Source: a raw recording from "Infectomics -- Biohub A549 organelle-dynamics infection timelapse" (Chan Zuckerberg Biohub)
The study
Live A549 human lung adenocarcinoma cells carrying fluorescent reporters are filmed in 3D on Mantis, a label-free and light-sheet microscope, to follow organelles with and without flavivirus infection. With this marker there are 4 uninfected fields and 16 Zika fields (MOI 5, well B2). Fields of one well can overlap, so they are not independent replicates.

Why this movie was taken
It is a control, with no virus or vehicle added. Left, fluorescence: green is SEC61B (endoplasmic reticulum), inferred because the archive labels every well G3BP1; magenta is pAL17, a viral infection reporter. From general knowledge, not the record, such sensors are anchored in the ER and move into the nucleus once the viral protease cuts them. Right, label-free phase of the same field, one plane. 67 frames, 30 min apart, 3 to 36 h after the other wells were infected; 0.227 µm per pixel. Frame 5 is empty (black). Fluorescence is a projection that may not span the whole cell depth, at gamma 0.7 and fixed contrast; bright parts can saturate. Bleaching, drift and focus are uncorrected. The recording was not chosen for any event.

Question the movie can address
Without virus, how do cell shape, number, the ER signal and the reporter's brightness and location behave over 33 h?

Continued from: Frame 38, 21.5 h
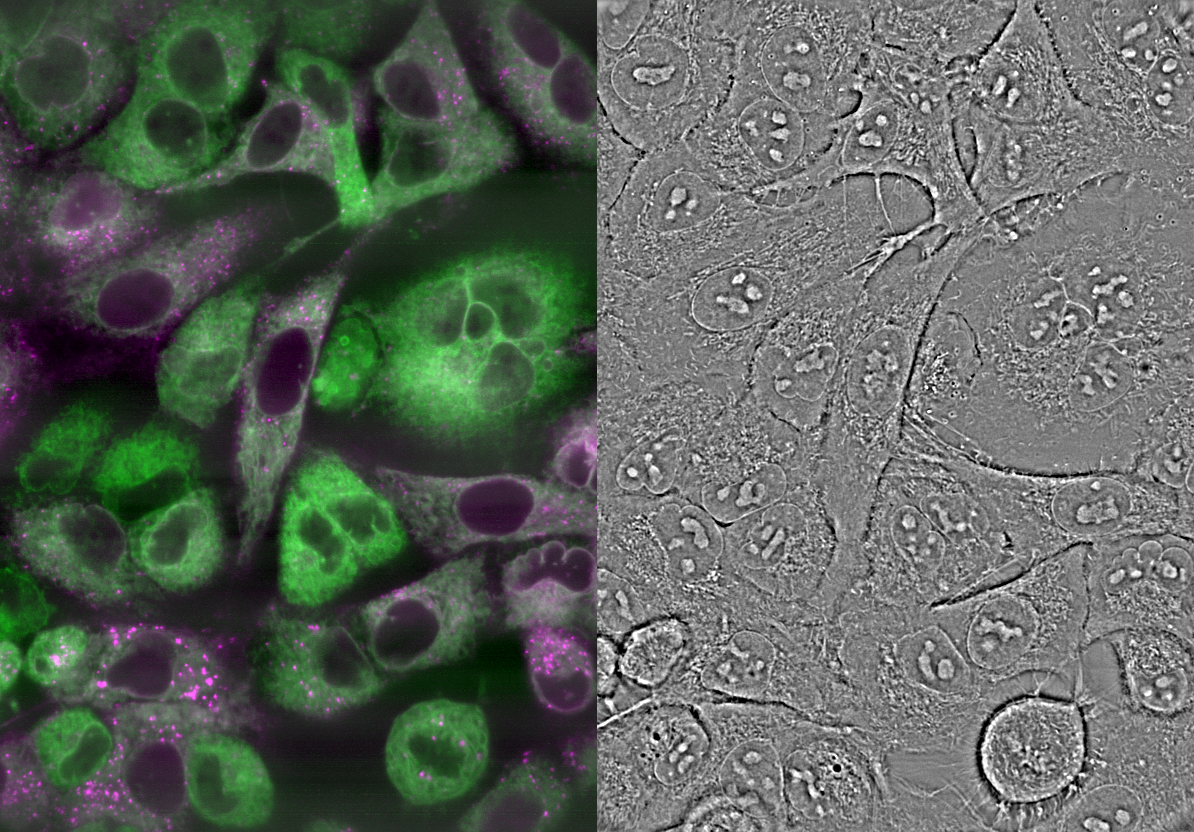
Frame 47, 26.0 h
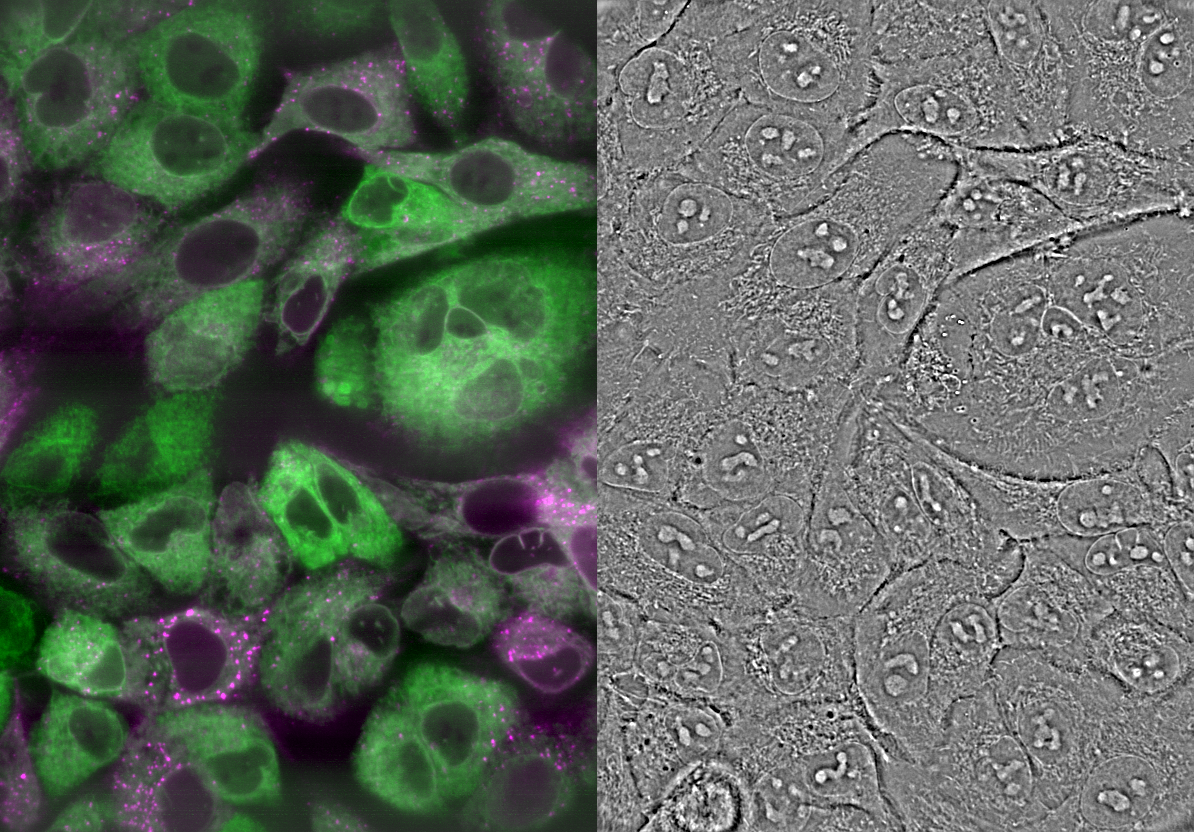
The spindle-shaped cell beside the nucleus-free product has divided, which tests where its weak nuclear reporter sits. By 22.0 h its nuclear rim was gone, SEC61B threaded among dark patches, probably chromosomes, and the nuclear reporter had dispersed. At 22.5 h its body was round with a cleared centre and one thin tail, and by 23.0 h two bodies lay along its long axis, the lower keeping a tail. By 24.0 h the upper daughter had separate ER-lined nuclear compartments and the lower a single nucleus; by 26.0 h the upper's had become one irregular nucleus. Reporter in their nuclei is back near the parent's weak level, consistent with re-import of a soluble pool without virus, though thin overlying ER could exaggerate it.

The lower-right round cell had divided by 22.5 h. Then one of the former wedge-shaped pair lost its nuclear rim by 23.0 h and split by 24.0 h while its partner stayed in interphase, which shows that the two were separate cells. All four daughters have flattened. The SEC61B-rich migrating cell shortened, then wedged against the folded-nucleus cell.

The migrating cell with plain nuclear reporter at 3-12 h, now toward the right edge, has lost most of it without dividing: its nucleus fell from about 0.6 of the surrounding cytoplasm to about 0.2 by 25.5 h.

The nucleus-free product persists over 22 h after division, its globules briefly brighter at 24.0-25.0 h.

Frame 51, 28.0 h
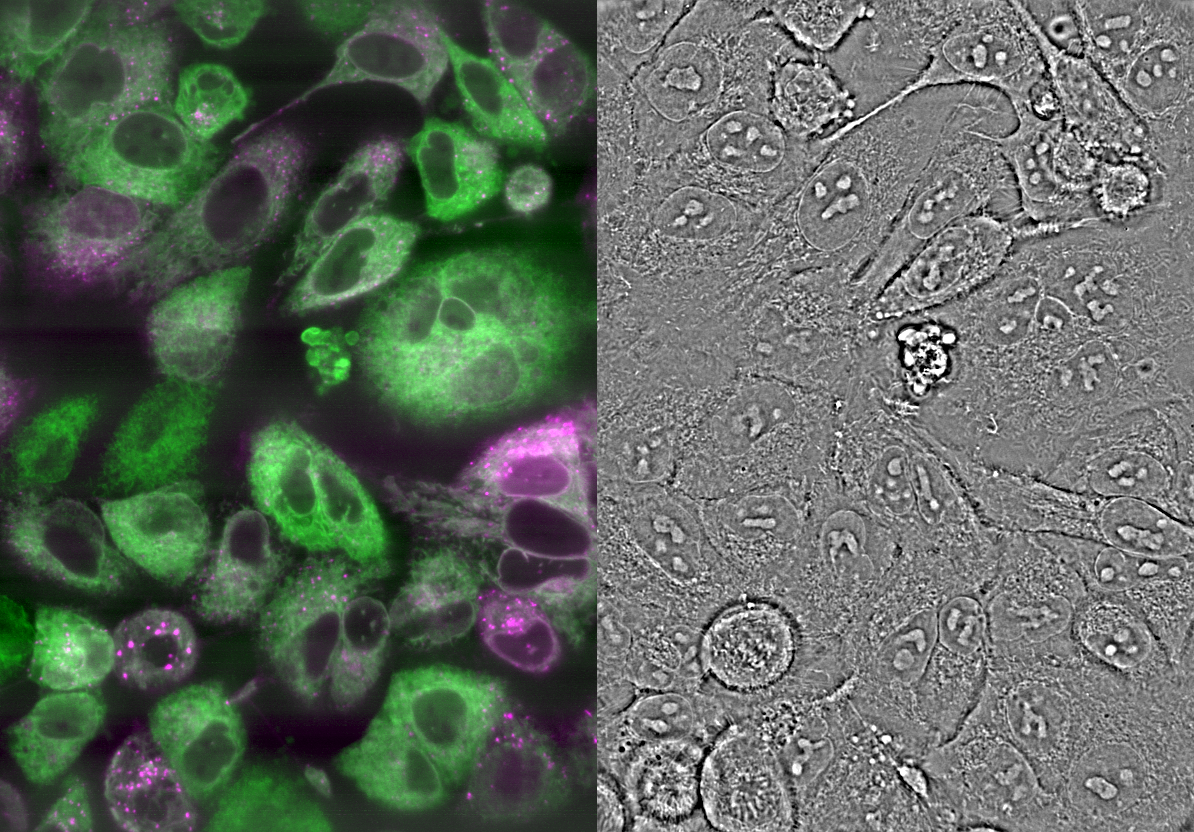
The nucleus-free product has collapsed, about 23 h after the abnormal division. By 26.5 h its thin cytoplasm had drawn up into a cluster of SEC61B-rich blebs and vesicles, still compact at 28.0 h. Its abrupt fragmentation looks apoptosis-like, which other work shows is possible without a nucleus; loss of short-lived proteins it could not replace is one possible trigger. The adjoining multinucleate cell remains spread with its ER-lined clefts, so the damage is local.

Elsewhere proliferation continues. The reporter-rich upper cell, which rounded and blebbed repeatedly at 8-13 h without dividing, rounded again by 27.0 h and this time split by 27.5 h, so those contractions did not prevent a later mitosis. Another cell in the upper group lost its nuclear outline by 27.0 h, rounded, and formed two bodies by 28.0 h. Two reporter-rich lower-left cells have also rounded without clear nuclear rims, probably in mitosis, yet keep their puncta, suggesting these are not dispersed by envelope breakdown.

The spindle-shaped cell beside the multinucleate one retracted its long tail after 27.5 h. A reporter-rich cell at the right edge shows diffuse nuclear reporter, without a general shift.

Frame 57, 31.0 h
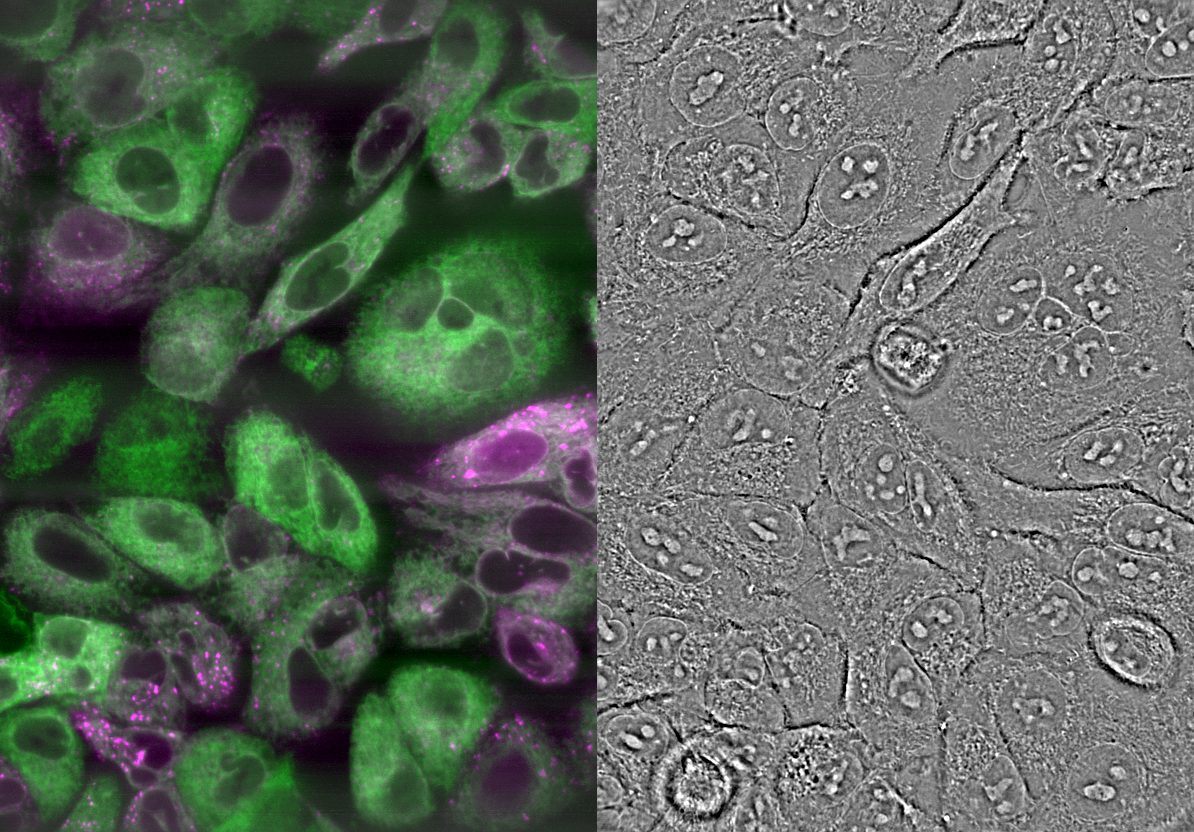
The two reporter-rich lower-left cells were indeed in mitosis. The upper one became two bodies by 28.5 h and the other by 29.5 h. Both daughters of each received puncta, and dark nuclear outlines re-formed among them as they respread. The puncta thus survived division and were shared out like discrete bodies, as expected of endolysosomes or aggregates rather than a soluble pool. A different cell beside them has stayed rounded since about 18.0 h, some 13 h, far longer than any completed mitosis here, so it may be arrested or dying.

The upper-right daughters have also flattened and rebuilt nuclei. The collapsed nucleus-free product drew its blebs into one compact body by 28.5 h; its SEC61B faded and then returned, probably from depth changes. The spindle-shaped cell has stretched into a long process toward its upper neighbour.

The reporter-rich right-edge cell now has strong diffuse nuclear reporter, about 0.8 of its median cytoplasmic level and several times that of most nuclei here. Without virus, high expression with leakage or non-viral cleavage could mimic infection. Its reporter-rich neighbour below has rounded since 30.0 h, yet keeps a nuclear outline, so mitosis is unproven.

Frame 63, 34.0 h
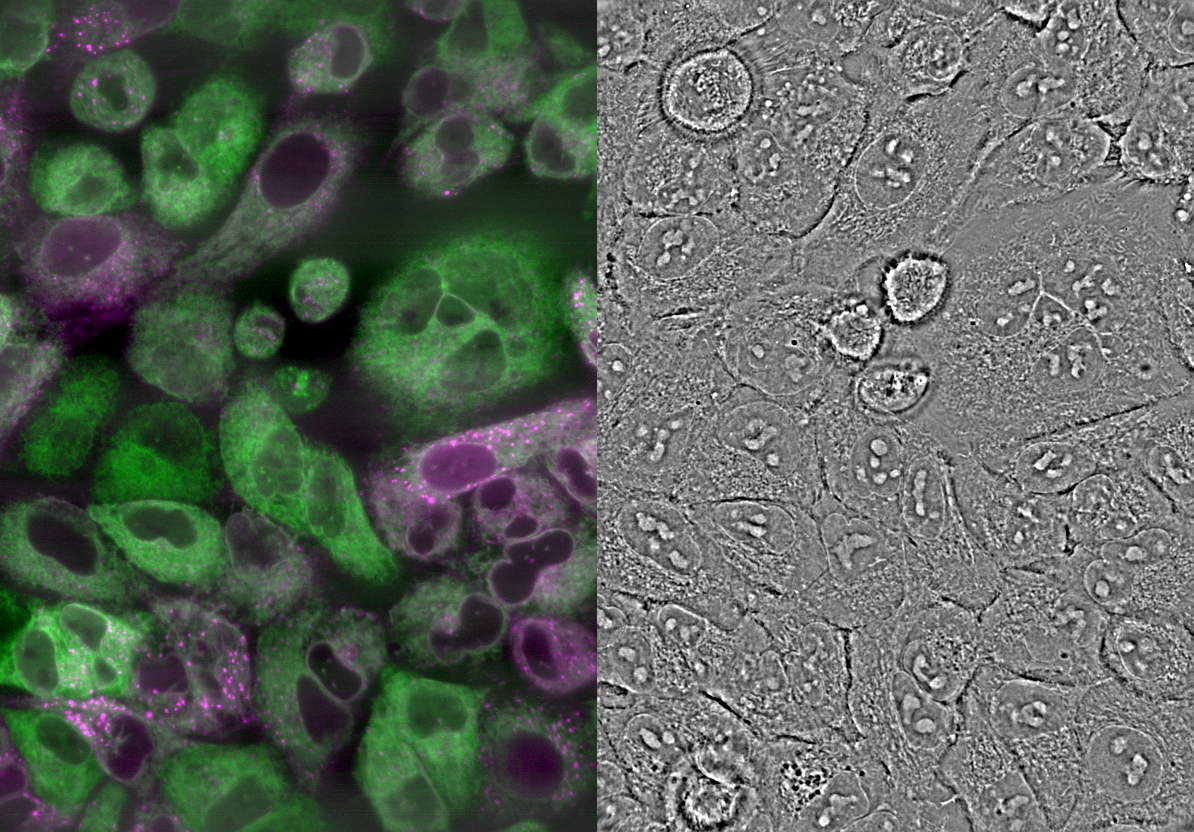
Proliferation continues late in this virus-free control, with mitosis taking an hour or less from rounding to cleavage. The spindle-shaped cell kept its nucleus until 32.5 h, drew in its long process and rounded by 33.0 h with SEC61B membranes around a cleared centre. By 33.5 h it was two bodies joined by a reporter-bearing neck, and they are separate but still round at 34.0 h. An upper-left cell lost its nuclear rim by 31.5 h, its ER gathering into bright clumps, and cleaved by 32.5 h; both daughters have rebuilt nuclei. A cell beneath the nuclear-reporter cell lost its nuclear rim at 32.0 h and split by 32.5 h, one daughter showing two ER-lined compartments. It is the migrating cell whose nucleus held plain reporter at 3-12 h, so that early signal did not stop it from cycling. Another at the upper left has just rounded on retraction fibres.

The rounded reporter-rich right-edge cell reflattened undivided, with nucleoli, so its rounding was probably contractile. Its neighbour's nuclear reporter persists, though lower than at 31.0 h, with no general shift. The multinucleate cell stays in interphase, the collapsed nucleus-free product stays compact, and the lower-left rounded cell has still not flattened.

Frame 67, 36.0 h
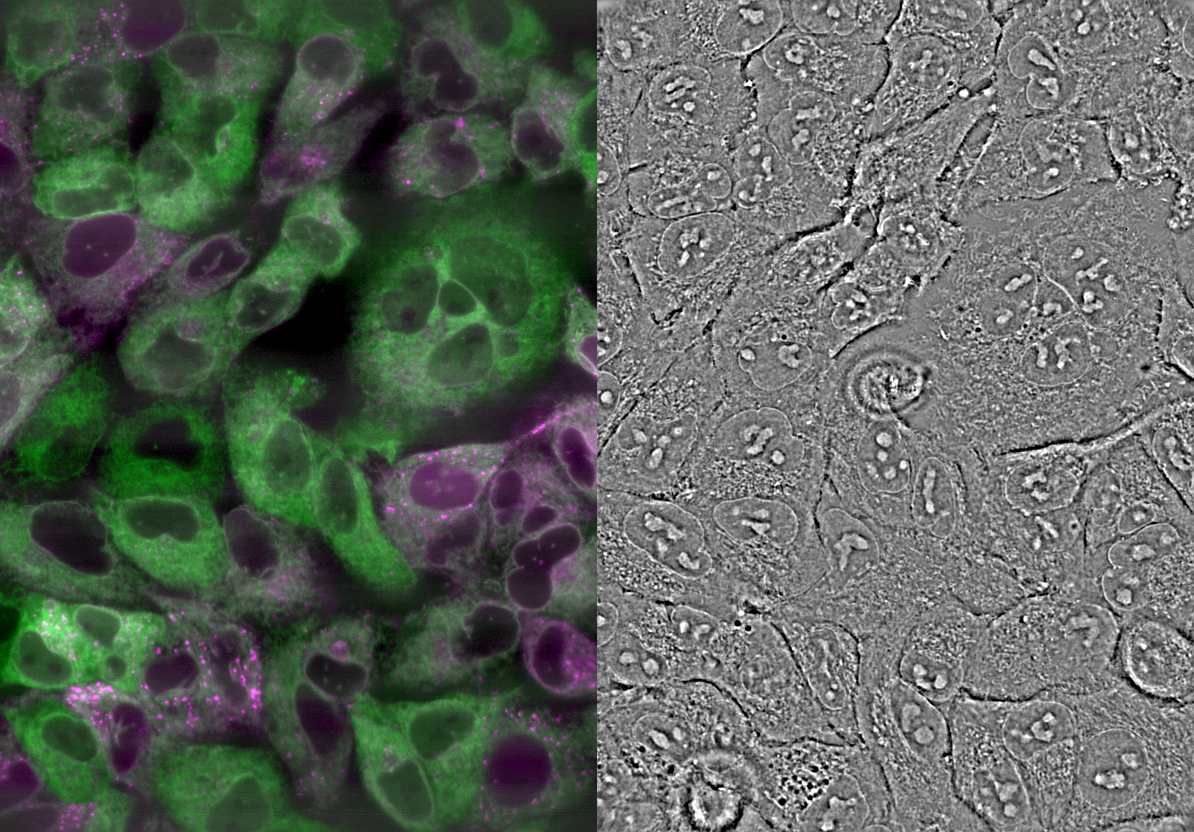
Three late divisions are returning cells to interphase, so this virus-free culture is still proliferating at the end. The upper-left round cell had cleaved by 34.5 h, and its daughters soon flattened with nucleoli. The spindle-shaped cell's daughters also respread, the lower one's ER-lined compartments giving way to one nucleus.

A tailed upper cell lost its weak diffuse nuclear reporter by 34.5 h while its indented SEC61B rim was still visible, perhaps because the envelope had begun to leak. By 35.0 h membranes threaded its centre; by 35.5 h two bodies lay along the tail axis, and both are now flattening.

The reporter-rich right-edge cell rounded again at 34.5-35.0 h but kept a single SEC61B-free nuclear area and has not cleaved, so contraction fits better than mitosis. Its neighbour's nuclear reporter persists at about its 34.0 h level, now close to that of its cytoplasm. The nucleus-free remnant now looks defocused in phase, so it may be lifting off. The multinucleate cell never divided again. Over 33 h cells became more crowded, without a general reporter shift into nuclei.

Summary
Virus-free A549 cells divided, crawled and filled most of the open space over 33 h. SEC61B showed the ER spreading through flat cells, lining interphase nuclei and, during mitosis, surrounding a cleared centre before nuclear outlines re-formed. Most divisions followed this cycle, usually cleaving within about an hour of rounding; some cells kept a tail and split along its axis (13.5, 16.0, 23.0, 35.5 h).

One round cell instead split into three bodies by 3.5 h, probably through a multipolar spindle. Two of them apparently re-merged by 6.5-7.5 h into a multinucleate cell that stayed spread and undivided to 36.0 h. The third, with no visible nucleus, respread, gathered its ER into globules from 12.5 h and collapsed by 26.5 h.

Other cells blebbed, contracted and respread without dividing, showing that rounding alone does not mean mitosis. One of these, the reporter-rich upper cell, did divide later, at 27.5 h. Another cell at the lower left stayed rounded from about 18 h to the end. Reporter puncta passed to daughters in two divisions (28.5-29.5 h). Some nuclei carried diffuse reporter from the first frame, without any general shift.

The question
Largely. Shape and number are answered best: the frames from 3.0 to 36.0 h show individual cells giving way to a crowded layer, with roughly twice as many nuclei by eye, though cells also crossed the field edges. Apart from mitotic rearrangement and the nucleus-free product, SEC61B stayed a reticular, nucleus-lining signal. Its bright end dimmed by about 40% between 9 and 36 h, and by about 25-35% in two other uninfected fields and one infected field, so bleaching or imaging is a likelier cause than biology.

The reporter stayed mostly cytoplasmic and uneven between cells. Nuclear signal was present at 3.0 h and on average weakened: in about 15 nuclei sampled per time it was near 0.7 of the surrounding cytoplasm at 3.0-8.5 h and 0.4-0.5 at 26.0-35.5 h. Strong nuclear reporter at 31.0-36.0 h was confined to one right-edge cell. Compact, bright nuclear reporter areas went from 2 to 1 here between the first and last frames, and from 5 and 1 to none in two other uninfected fields. In one Zika field they rose from 1 to about 10-13 after 27 h. The virus-free background is therefore real but does not grow as it does with infection. Fields of one well may overlap, so its frequency remains uncertain.

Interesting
1. The nucleus-free product kept its shape for about 23 h, then fragmented by 26.5 h. It may have exhausted short-lived proteins it could not replace. That it lacked a nucleus is fairly likely; the cause of collapse is a guess. A DNA dye, a caspase sensor and caspase inhibition would test both.

2. The multinucleate cell kept ER-lined clefts between its nuclei and did not divide for some 29 h after apparent re-merging, while neighbours did. Failed cytokinesis followed by arrest is plausible, with moderate confidence; a long cycle also fits, since one ordinary cell went from 3.0 to 32.0 h before its first division. Membrane, DNA and FUCCI markers, with p53/p21 staining or knockdown, could decide.

3. The clearest early nuclear reporter faded without mitosis: one migrating cell's nucleus fell from about 0.6 of its surrounding cytoplasm at 3.0 h to 0.2 by 25.5 h, and the cell divided normally at 32.5 h. In another cell weak nuclear reporter dispersed at mitosis and returned (22.0-26.0 h), whereas puncta survived division. This suggests a soluble pool alongside discrete bodies, perhaps a cleaved or leaked fraction that turns over. I am moderately confident of two pools, but not of their identity; bleaching alone should not change the ratio. Blotting for cleaved reporter, a cleavage-resistant mutant and LAMP1 co-imaging would test leakage, non-viral cleavage and endolysosomal origin.

